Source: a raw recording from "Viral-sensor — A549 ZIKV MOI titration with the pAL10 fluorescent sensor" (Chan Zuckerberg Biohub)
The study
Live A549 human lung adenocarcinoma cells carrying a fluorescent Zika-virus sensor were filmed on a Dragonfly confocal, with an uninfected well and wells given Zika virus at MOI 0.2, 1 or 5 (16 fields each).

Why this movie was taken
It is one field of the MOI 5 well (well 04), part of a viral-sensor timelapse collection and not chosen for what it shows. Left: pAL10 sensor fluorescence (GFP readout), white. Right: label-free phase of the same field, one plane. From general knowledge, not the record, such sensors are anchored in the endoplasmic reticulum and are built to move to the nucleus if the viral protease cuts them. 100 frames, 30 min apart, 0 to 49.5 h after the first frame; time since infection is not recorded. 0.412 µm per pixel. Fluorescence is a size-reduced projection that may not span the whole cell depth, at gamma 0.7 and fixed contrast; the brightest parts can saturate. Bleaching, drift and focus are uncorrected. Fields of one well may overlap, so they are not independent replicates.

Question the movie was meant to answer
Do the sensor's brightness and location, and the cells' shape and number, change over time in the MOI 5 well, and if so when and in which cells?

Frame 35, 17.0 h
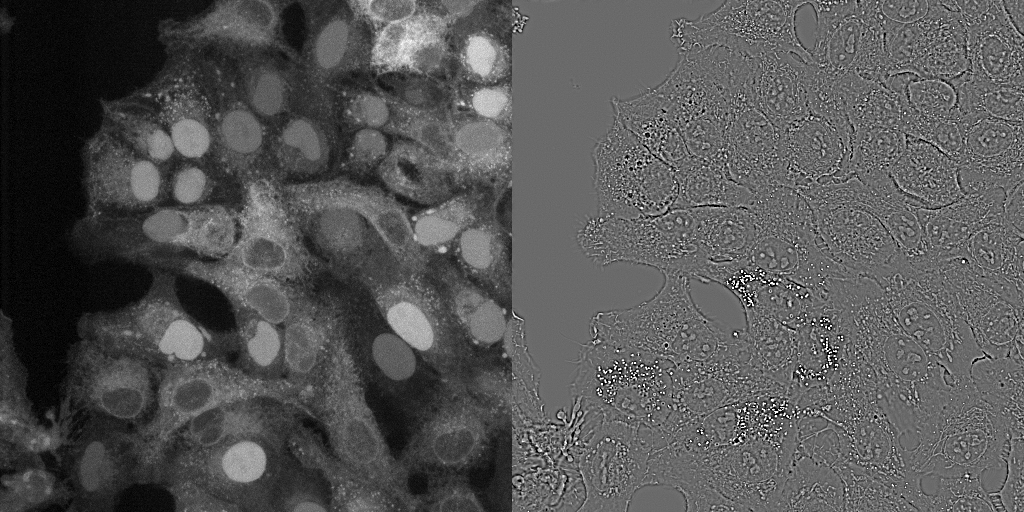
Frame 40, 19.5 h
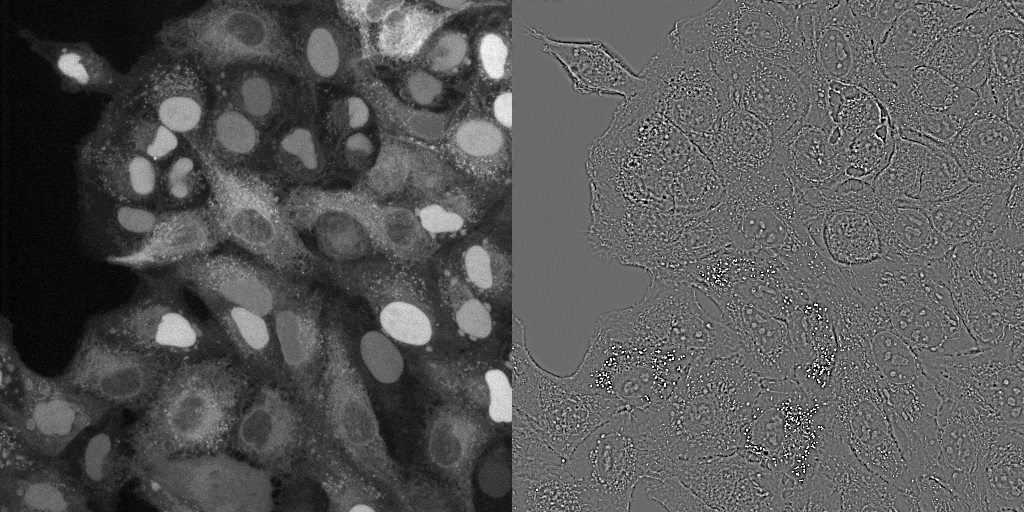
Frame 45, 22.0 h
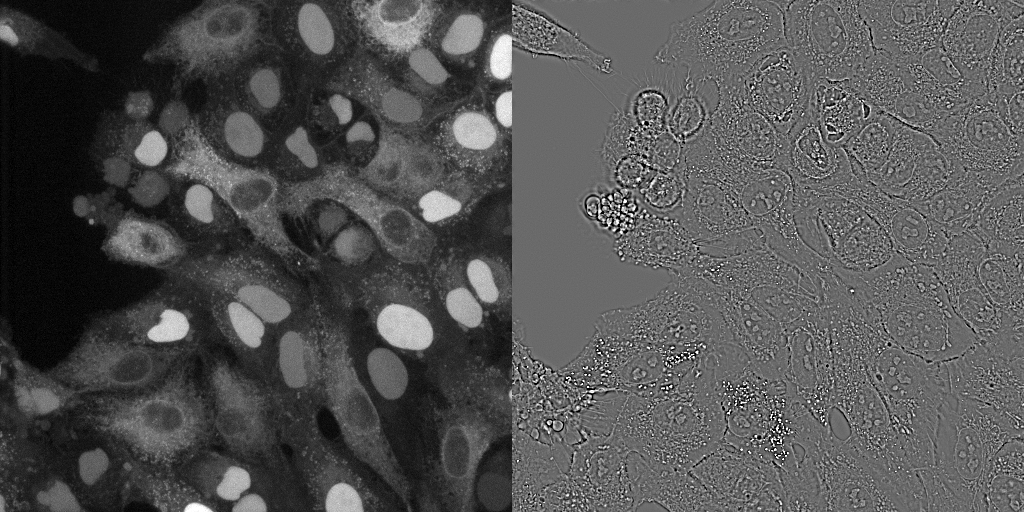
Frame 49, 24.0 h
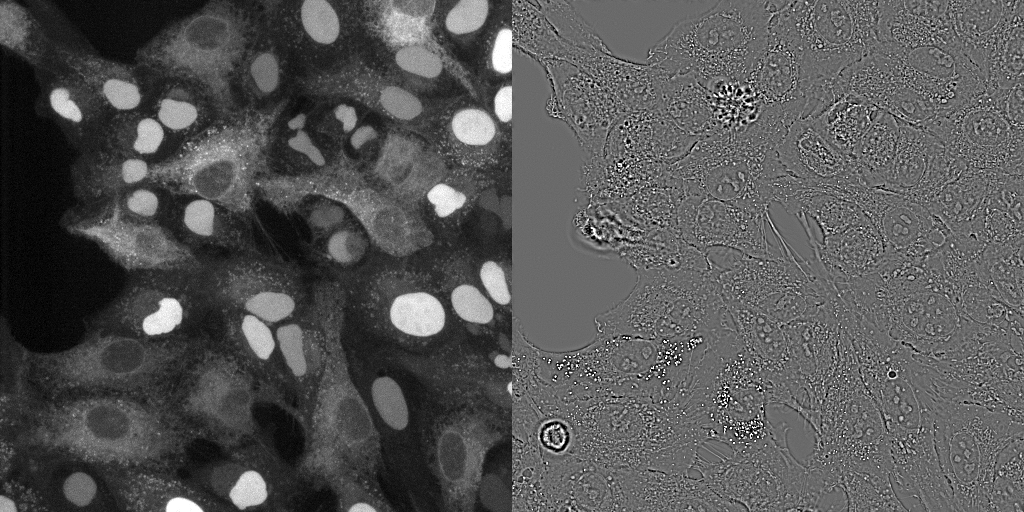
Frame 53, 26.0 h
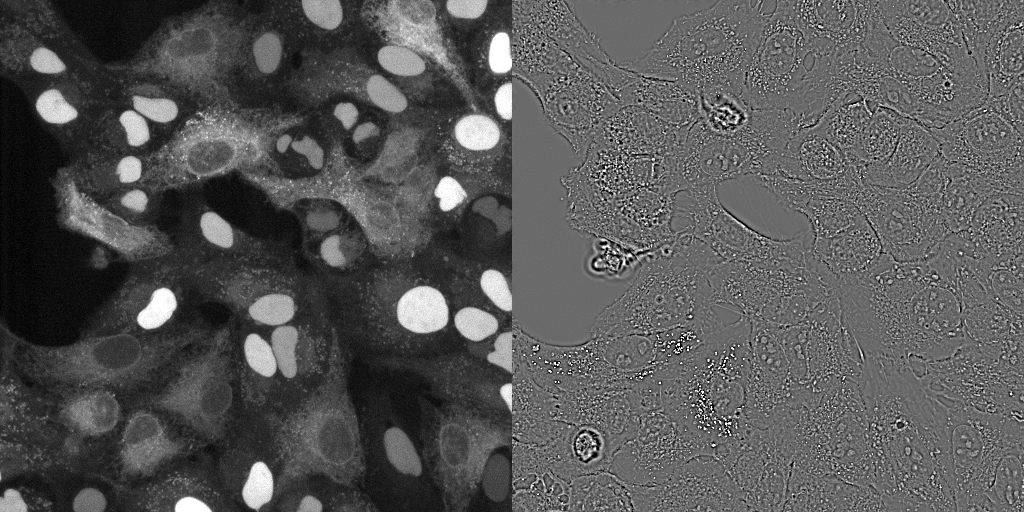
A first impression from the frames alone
Nuclear distortion often appears just after a converted cell divides. The frames show that the large converted cell keeps a smooth, oval nucleus for many hours, divides at about 32-33.5 h, and has daughters with irregular, notched nuclei from about 36 h. The upper pair become half-moons within a few hours of division, the central pair includes a persistent crescent, and one lower-sheet daughter is bilobed as soon as its nucleus refills. Three neighbouring central nuclei that convert early and are not seen to divide stay comparatively smooth. The notes explain distortion by growing compartments pressing on intact nuclei. My inference is an added route: the envelope may reassemble around virus-remodelled ER or missegregated chromosomes. Division cannot be the only cause, because the upper-left cell became a crescent at 38-38.5 h without a visible mitosis just before.

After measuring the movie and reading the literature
Infected nuclei often look misshapen after division
In one Zika-infected well, 18 of 38 recently divided nuclei were clearly dented or lobed soon after the virus sensor entered them, against 0 of 14 nuclei with no recent division seen, but too few uninfected divisions were filmed to say the virus is responsible.

Three needed tests are missing: blinded scoring, a measured comparison with uninfected divisions, and markers for chromatin, envelope, ER and virus. What follows is an association in one infected well.

A dividing cell dissolves its nuclear envelope and rebuilds it from ER, the membrane that Zika virus reorganises. The first reader saw misshapen nuclei follow division. The named cases are partly as described. The large bright cell was smooth for about 16 h and divided at frames 66-68; its upper daughter looks notched by frame 75, but falls below 0.92 solidity only about 9 h after division. The upper pair became half-moons against a dim disc, but divided before the sensor clearly entered the nucleus. The central crescent is real. The lower bilobed daughter mostly rounds up again.

In three fields I traced nuclei back and compared those with a recent mitosis with those where none was seen. Soon after conversion or refilling, 18 of 38 recently divided nuclei had solidity below 0.95, against 0 of 14 others (Fisher p=0.0009). The field counts are uneven: 4/17 in the main movie, 8/10 and 6/11 in the other two. The 38 come from about 26 mitoses, so the p values are optimistic. Three clearly oval parents in one field gave notched or lobed daughters within about 1-3 h.

Against the reading: 20 of 38 divided nuclei stayed above threshold. The title's own group, daughters of already converted cells, gives only 6/15, 1/6 in the main movie, and no significant difference at 4-10 h (p=0.085). Undivided nuclei also distort later (other5 t77 and t100). Some nuclei were lobed at the start or before division, and an uninfected daughter is bilobed. Labels were not blind, ambiguous tracks were dropped, and overlap in the projection can mimic lobes.

Cause is untested. Discs in the notches suggest a compartment pressing on small young nuclei; multilobes and fragments suggest faulty reassembly or missegregation. The nearest paper opened, PMC5180086, already reports Zika-induced lagging chromosomes and micronuclei in neural progenitors. PMC10754076 describes perinuclear ER compartments. ANKLE2, which Zika NS4A binds (PMC11796389, abstract) and flies need for nuclear reassembly (PMC11835388), is only a lead. What is left is a timing association worth a blinded, controlled test.

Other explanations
Rivals overlap; probabilities do not add up.
1. Compartment growth deforms nuclei and mitosis is incidental, about 25% as sole cause, very likely as a co-cause. For: late distortion without recent mitosis (N nuclei other5 t77 notched by frame 40, t100 bent by about frame 53; probable sisters other4 t57 lobed about 5 h and t61 about 16-17 h after mitosis); the reader's upper-left cell, which I did not trace. Against: N 0/14 early.
2. Baseline lobulation of this A549 line, unrelated to virus, about 25%. For: other5 t66 multilobed at frame 2, uninfected bilobed daughter, some parents already indented or multinucleate (other4 t54, possibly t63/t71). Against: nothing measured; controls too sparse.
3. Selection: non-blind labels, smooth nuclei easier to trace, crowded small daughters, about a dozen ambiguous tracks dropped (some distorted, e.g. other5 t90, t78), about 25% that this makes most of the difference.
4. Chromosome missegregation for lobes and fragments (other4 t108): plausible for a subset, no chromatin marker.

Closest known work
Nearest, opened: PMC5180086 (passages): live H2B imaging of Zika-infected neural progenitors shows more abnormal mitoses, lagging chromosomes, micronuclei and multipolar spindles than mock. Same: infection and abnormal mitotic outcome. Left as new: only the timing of dented or lobed daughter nuclei in an epithelial line with a protease sensor, and without an adequate mock comparison.
PMC10754076 (opened, passages): ZIKV ER clusters merge into perinuclear main replication compartments; no nuclear dents or mitosis in the passages returned.
PMC13517270 (opened, no match for nuclear-shape words; abstract): Zika NS3-driven compartment adjacent to the nucleus.
PMC11835388 (opened, passages): Drosophila Ankle2-PP2A in nuclear reassembly; cites Zika targeting of Ankle2. A lead only.
PMC11796389 (not opened, abstract): Zika NS4A interacts with ANKLE2. PMC11103583 (not opened, abstract): ANKLE2 dysfunction and abnormal nuclear morphology.
PMC9640912 (not opened, abstract): protease-dependent live dengue reporter of ER.

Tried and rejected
First impression from other4 frames 31-41 was that nuclei distort without dividing; tracing back linked most of the lobed ones to earlier mitoses. Raw solidity was noisy at conversion, so smoothed outlines were used. Automatic pair detection also caught side-by-side nuclei that had not divided; these were removed by eye. Uninfected nuclei were not segmented: they are dim holes in the cytoplasmic signal, and divisions were few. Artefacts: no duplicated frames. The projection can merge overlapping nuclei or micronuclei into a false lobe, and can hide or create a notch seen edge-on; touching neighbours gave false solidity drops (t153, frames 74-76); saturation and gamma thicken bright late outlines. These could produce single cases. They affect N as well, but crowded daughter pairs may be affected more. Lobes seen in unsaturated pre-conversion frames over many hours are unlikely to be saturation. Half-moons are convex, so solidity under-calls them.

